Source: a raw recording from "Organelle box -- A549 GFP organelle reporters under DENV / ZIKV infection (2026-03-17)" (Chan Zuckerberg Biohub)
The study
Live A549 human lung adenocarcinoma cells, each well carrying one GFP-tagged organelle marker, were imaged in 3D every 6 h on a spinning-disk confocal, either uninfected or after dengue or Zika virus was added. The collection pairs organelle reporters with label-free phase across conditions.

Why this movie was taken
It is one of nine fields from the Zika well D2 with the chromatin marker; dengue (well C2) and uninfected (well A2) fields share its layout and fixed contrast. Left: GFP-tagged H2BC21, a maximum projection that may not span the cells' whole depth, shown with gamma 0.7; the brightest parts can saturate. Right: label-free phase, one plane, reconstructed from brightfield. Scale 0.353 µm per pixel. There are only 5 frames, at 0, 6, 12, 18 and 24 h after the first; filming began a few hours after virus was added, exact delay and dose not given. No channel reports which cells are infected. Cells can move, divide or detach unseen between frames. No correction for bleaching, drift or focus was added. Fields of one well may overlap and are not independent replicates. The field was not chosen for what it shows.

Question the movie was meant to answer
Over 24 h in a Zika-exposed well, do the number, shape or chromatin pattern of nuclei, or the look of the cells in phase, change or stay the same?

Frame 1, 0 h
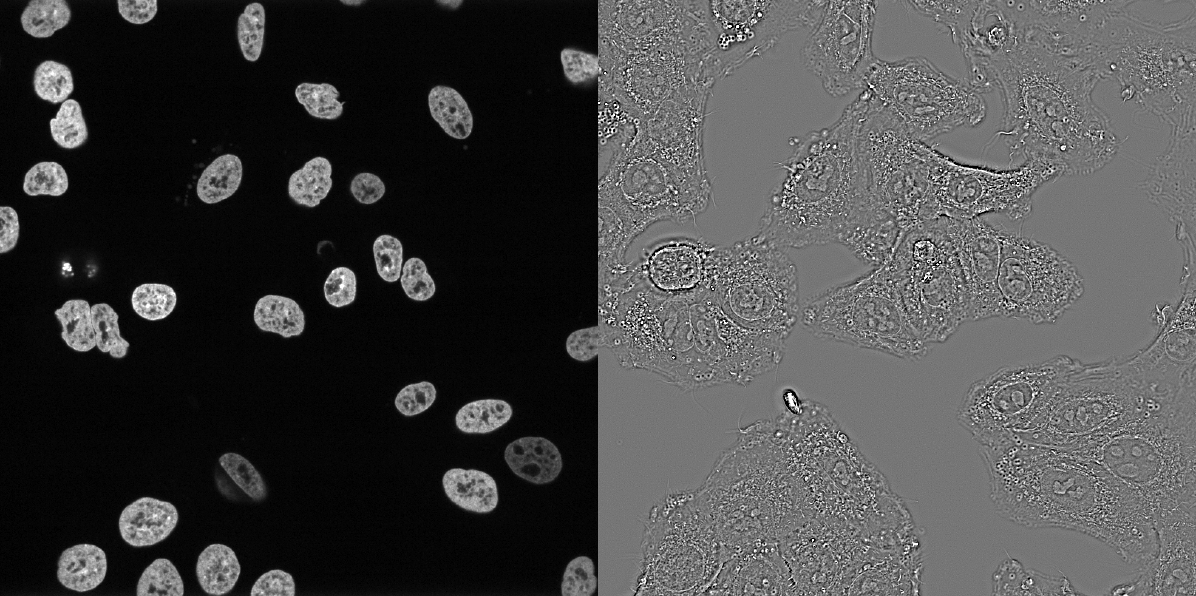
A549 cells are lung epithelial carcinoma cells that spread in flat islands, divide roughly daily in healthy culture and can mount an interferon response. H2BC21 is a core histone, so its GFP tag follows DNA packing: chromatin fills the nucleus, nucleoli appear as dark voids, and compaction in mitosis or apoptosis makes the signal brighter and more clumped. Zika's RNA genome replicates in the cytoplasm on remodelled ER, although in other studies its NS5 protein also enters the nucleus (PMC6953166). A nuclear effect could therefore be direct, or come through ER crowding, stress, disturbed division or death. The experiment asks whether such effects emerge over 24 h.

A few hours after exposure, the population looks mostly interphase and attached. About thirty nuclei have finely textured chromatin and clear nucleoli, and phase shows spread, granular cells with open space between islands. Some nuclei are lobed, and one of a touching pair carries a bud; A549 nuclei are often irregular, so this is not evidence of infection. Reporter level varies from cell to cell. One rounded cell holds only small, intense chromatin clumps, which could be apoptotic fragments or part of a mitotic cell lying mostly outside the projection. Faint puncta beside another nucleus may be micronuclei or histone-containing debris. Nothing yet identifies an infected cell, so this serves as the starting reference.

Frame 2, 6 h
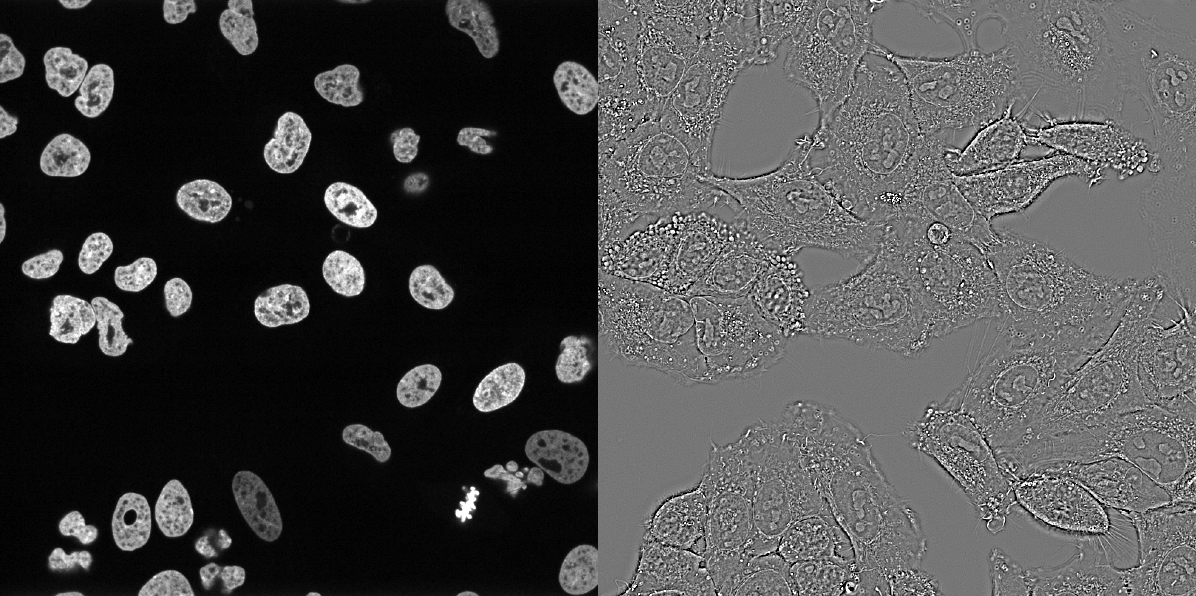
The population is still cycling, so Zika exposure has not imposed any general block on division by this point. About thirty nuclei have become somewhat over forty, though migration into the field may contribute. Four small, finely textured nuclei now lie above the touching pair, where one nucleus and the rounded cell had been. Both probably divided, so the rounded cell's intense clumps were more likely mitotic chromatin than apoptotic fragments, although the divisions themselves went unseen.

One cell now holds a compact, saturated chromatin plate, consistent with metaphase seen edge-on, within a thick-edged body. In the lowest island, two pairs of small, lobed nuclei in thick-edged, newly compact cells look like recent daughters. Their partitioned shape fits early G1, while envelopes are still smoothing over separate chromosome groups, and need not mean missegregation. Another nucleus is split into several lobes and micronucleus-like bodies, which is harder to explain that way and points to faulty mitosis or early apoptosis. Fragmented nuclei occur in uninfected A549 cells too, so this cannot be assigned to Zika. Most other nuclei keep normal interphase texture and nucleoli, and the cells remain spread and attached.

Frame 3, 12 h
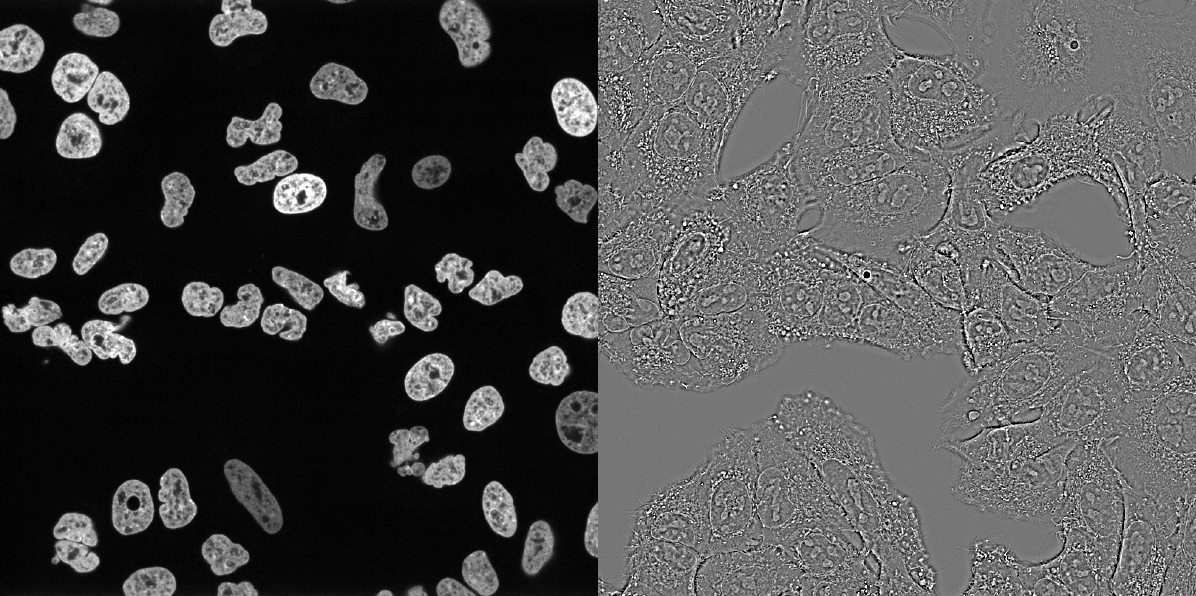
The population has kept dividing, so most nuclei are evidently not arrested or dying by 12 h. The count rises from a little over forty to about fifty-five, some perhaps by migration, and cells occupy more of the open space between islands. In the middle, several large oval nuclei have given way to clusters of smaller, closely spaced ones, most likely daughters of unseen divisions. The metaphase plate is gone, but its daughters cannot be traced with confidence.

Nuclear deformation is the other change. In the left island the touching pair has given way to strongly lobed nuclei, one a chain of lobes fitted around a compact granular mass in the cytoplasm of a well-spread cell. Many central nuclei are notched or lobed, and one small, irregular nucleus has a micronucleus-like body beside it. In the lowest island, one pair of lobed daughters has enlarged and filled out, as expected in G1, but an oval neighbour has become notched while keeping its area (about 230 µm²), so it probably deformed without dividing. Uneven post-mitotic reassembly and crowding could therefore explain only some of the shapes. In other cells Zika gathers ER into compartments beside the nucleus (PMC10754076), which might press on it; the granular mass here has no marker to say what it is. Nucleoli and fine chromatin texture persist in most nuclei, and phase shows no widespread rounding or detachment.

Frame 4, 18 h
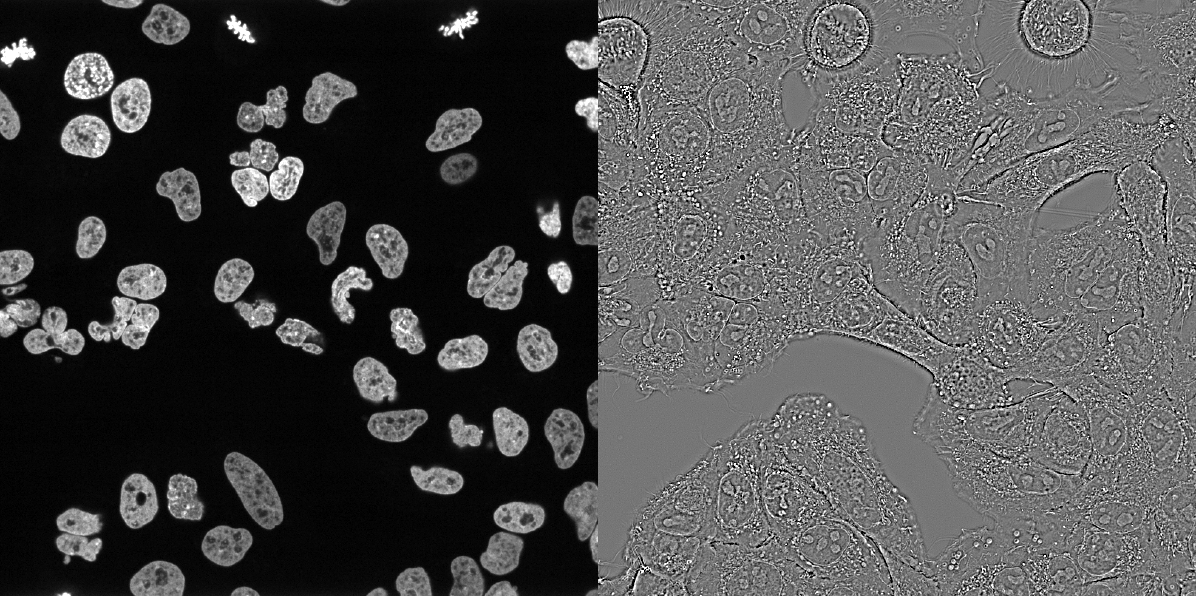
The population is still entering mitosis at 18 h, so many cells retain a working division programme. Three cells near the upper edge have rounded up on retraction fibres, and each holds an intense, ragged chromatin plate, consistent with late prometaphase or metaphase. Near the left one, a large round nucleus has coarse, granular chromatin around a persisting nucleolus, probably prophase. The brightest nucleus in the upper middle at 12 h has given way to two bright neighbours, probably daughters that inherited its high H2BC21 level. Nuclei now number between sixty and sixty-five, a smaller rise than before, though migration blurs the count.

Alongside these, more of the nuclei in the middle and left look strongly deformed: one is a crescent, one is split by a pale gap, and several are multilobed with coarser chromatin. In the left island a nucleus forms a trefoil, its lobes bordering the same kind of granular cytoplasmic mass seen at 12 h, inside a cell that stays flat and spread. The notched nucleus in the lowest island has shrunk by about a fifth, from 232 to 182 µm², and coarsened. Neither cell looks like one leaving mitosis, so deformation probably continues in interphase, by pressure from cytoplasmic contents, envelope weakness or early death; mitotic errors may explain others. Two small, bright nuclei at the right, in narrow, thick-edged but attached cells, could be new daughters or shrinking, condensed ones. Most nuclei keep nucleoli, and phase shows no widespread detachment.

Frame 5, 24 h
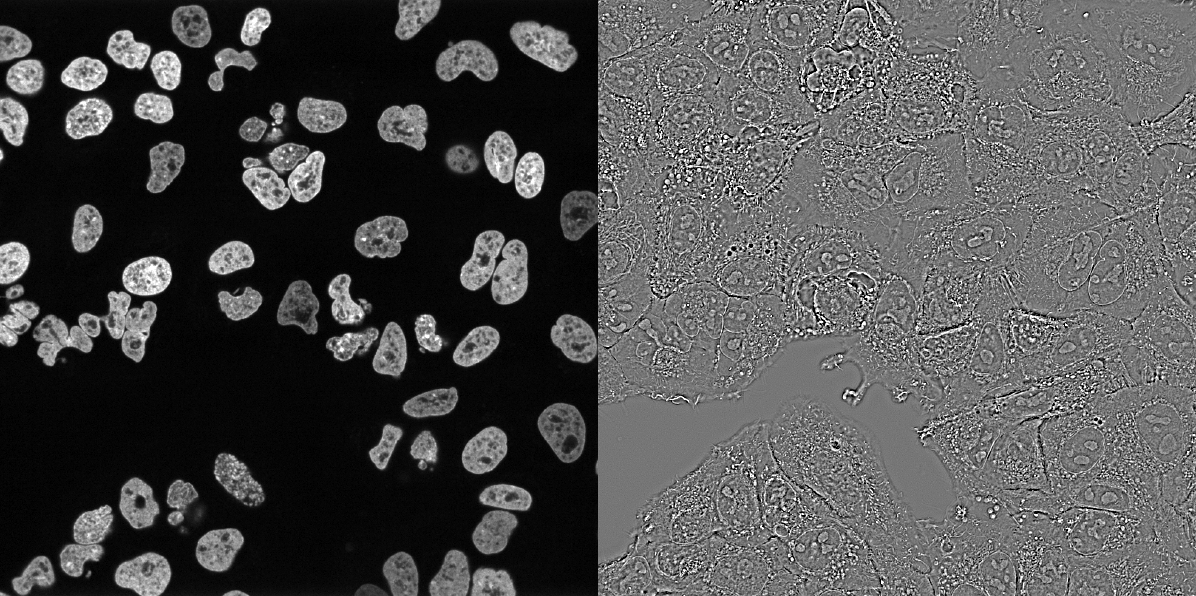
Division and nuclear fragmentation continue side by side, so 24 h brings neither arrest nor collapse. No metaphase plates remain. Five or more smaller nuclei sit where the upper-left plate, the probable prophase nucleus and its neighbours had been, so both mitotic cells likely divided. Two large nuclei lie near the upper-right plate's position and may be its daughters; one curves around a granular cytoplasmic mass. The two small bright nuclei at the right (under 90 µm² each) are gone and an equally bright oval pair of about 160 and 180 µm², with nucleoli, lies nearby, which favours daughters expanding into G1, though other cells could be the source. Nuclei number about sixty-five, little changed.

The middle plate's outcome looks less normal. A compact bright nucleus lies there, beside a contracted cell with a dim, smooth, curved nucleus tethered to a globule. Most of that cell's clear lobes in phase are this nucleus itself, not vacuoles. Another cell does have clear spaces beside its notched nucleus; in other studies Zika causes vacuoles in neural progenitors (PMC9555206), but stress or failed mitosis also fits. Deformed nuclei have not recovered: the left island stays multilobed, the crescent appears bilobed with fragments beside it, and a cluster above has broken into small bodies. In the lowest island the notched nucleus has shrunk further, to 127 µm², with fragments beside it, and the long nucleus has fallen from 338 to 211 µm² and become speckled. Such shrinkage in a cell that has not rounded fits early condensation at least as well as prophase. Most cells stay attached, and without an infection marker none of these changes can be assigned to virus.

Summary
A549 cells cycle asynchronously, and H2BC21 reports their chromatin: fine texture and nucleolar voids in interphase, dense plates in mitosis. Zika replicates in the cytoplasm, though its NS5 protein can enter the nucleus. At 0 h about thirty mostly interphase nuclei sat in spread islands. By 6 h there were somewhat over forty, with one metaphase-like plate and small, lobed pairs resembling recent daughters. By 12 h there were about fifty-five, and cells had filled much of the space between islands. Three rounded cells held mitotic plates at 18 h, beside a probable prophase nucleus. By 24 h these plates were gone, and smaller nuclei near one former plate suggest that at least some divisions finished; beside another lay a contracted cell with an abnormal nucleus. The count levelled near sixty-five, perhaps from crowding, slower division, loss or migration. Meanwhile lobed and fragmented nuclei accumulated, especially from 12 h. Some probably deformed in interphase: one nucleus became notched, shrank from about 230 to 127 µm² and fragmented without a visible division, and lobed nuclei in the left island bordered a granular cytoplasmic mass. Faulty mitosis, pressure from cytoplasmic contents and early death are all possible sources. Most cells remained attached.

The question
The movie answers the descriptive question partly and the viral one not at all. Nuclear number roughly doubled between 0 and 18 h, then changed little by 24 h, although migration prevents reading this as a division rate. Two uninfected fields also roughly doubled over 24 h (22 to 49 and 22 to 40 whole nuclei; 25 to 50 here by the same count), so growth shows no obvious Zika effect. Markedly indented or lobed nuclei rose here from 4% at 0 h to 14, 23, 29 and 26% at 6, 12, 18 and 24 h, while most nuclei kept nucleoli and fine texture. At 24 h the share was 18 and 7% in two other Zika fields, 15% in a dengue field and 8 and 7% in the uninfected ones, which had begun at 14 and 24% from few nuclei. This field is thus the extreme of those compared, and the ranges overlap. In phase, cells became more confluent, and a few looked contracted or had clear spaces at 24 h, without mass detachment. Infected cells are unmarked and each condition is one well, so a Zika effect on nuclear shape is possible but not shown. An infection marker and independent wells are needed.

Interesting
1. Several nuclei in the left island stayed lobed or fragmented from 12 to 24 h, and some lobes bordered a compact granular mass in the cytoplasm. They may be products of missegregation that never regained a single smooth envelope, or interphase nuclei pushed by that mass. In Zika-infected neural progenitors, multilobed nuclei are pushed to the periphery and traced to mitotic catastrophe, whereas other cell lines were much less affected (PMC9093132). Confidence is moderate for persistence, low for cause. Imaging every few minutes with lamin, tubulin and ER markers, followed by Zika antigen staining, would separate mitotic error from viral distortion.

2. What seems to be one nucleus in the lowest island kept a single large, round void at 6, 12 and 18 h, which looked irregular by 24 h. It could be a fused nucleolus or a nuclear invagination. Confidence is moderate that it is the same nucleus, low on identity. Fibrillarin and lamin labelling with full z-stacks would distinguish them.

3. The dim, long nucleus nearby covered about 280 µm² at 6 and 12 h and 338 µm² at 18 h, then 211 µm² and speckled at 24 h. This could be growth through S/G2 into prophase, or stress-related condensation; the loss of over a third of its area in an unrounded cell leans towards the latter. Confidence is low. A FUCCI reporter, phospho-H3 staining and a caspase reporter would decide.

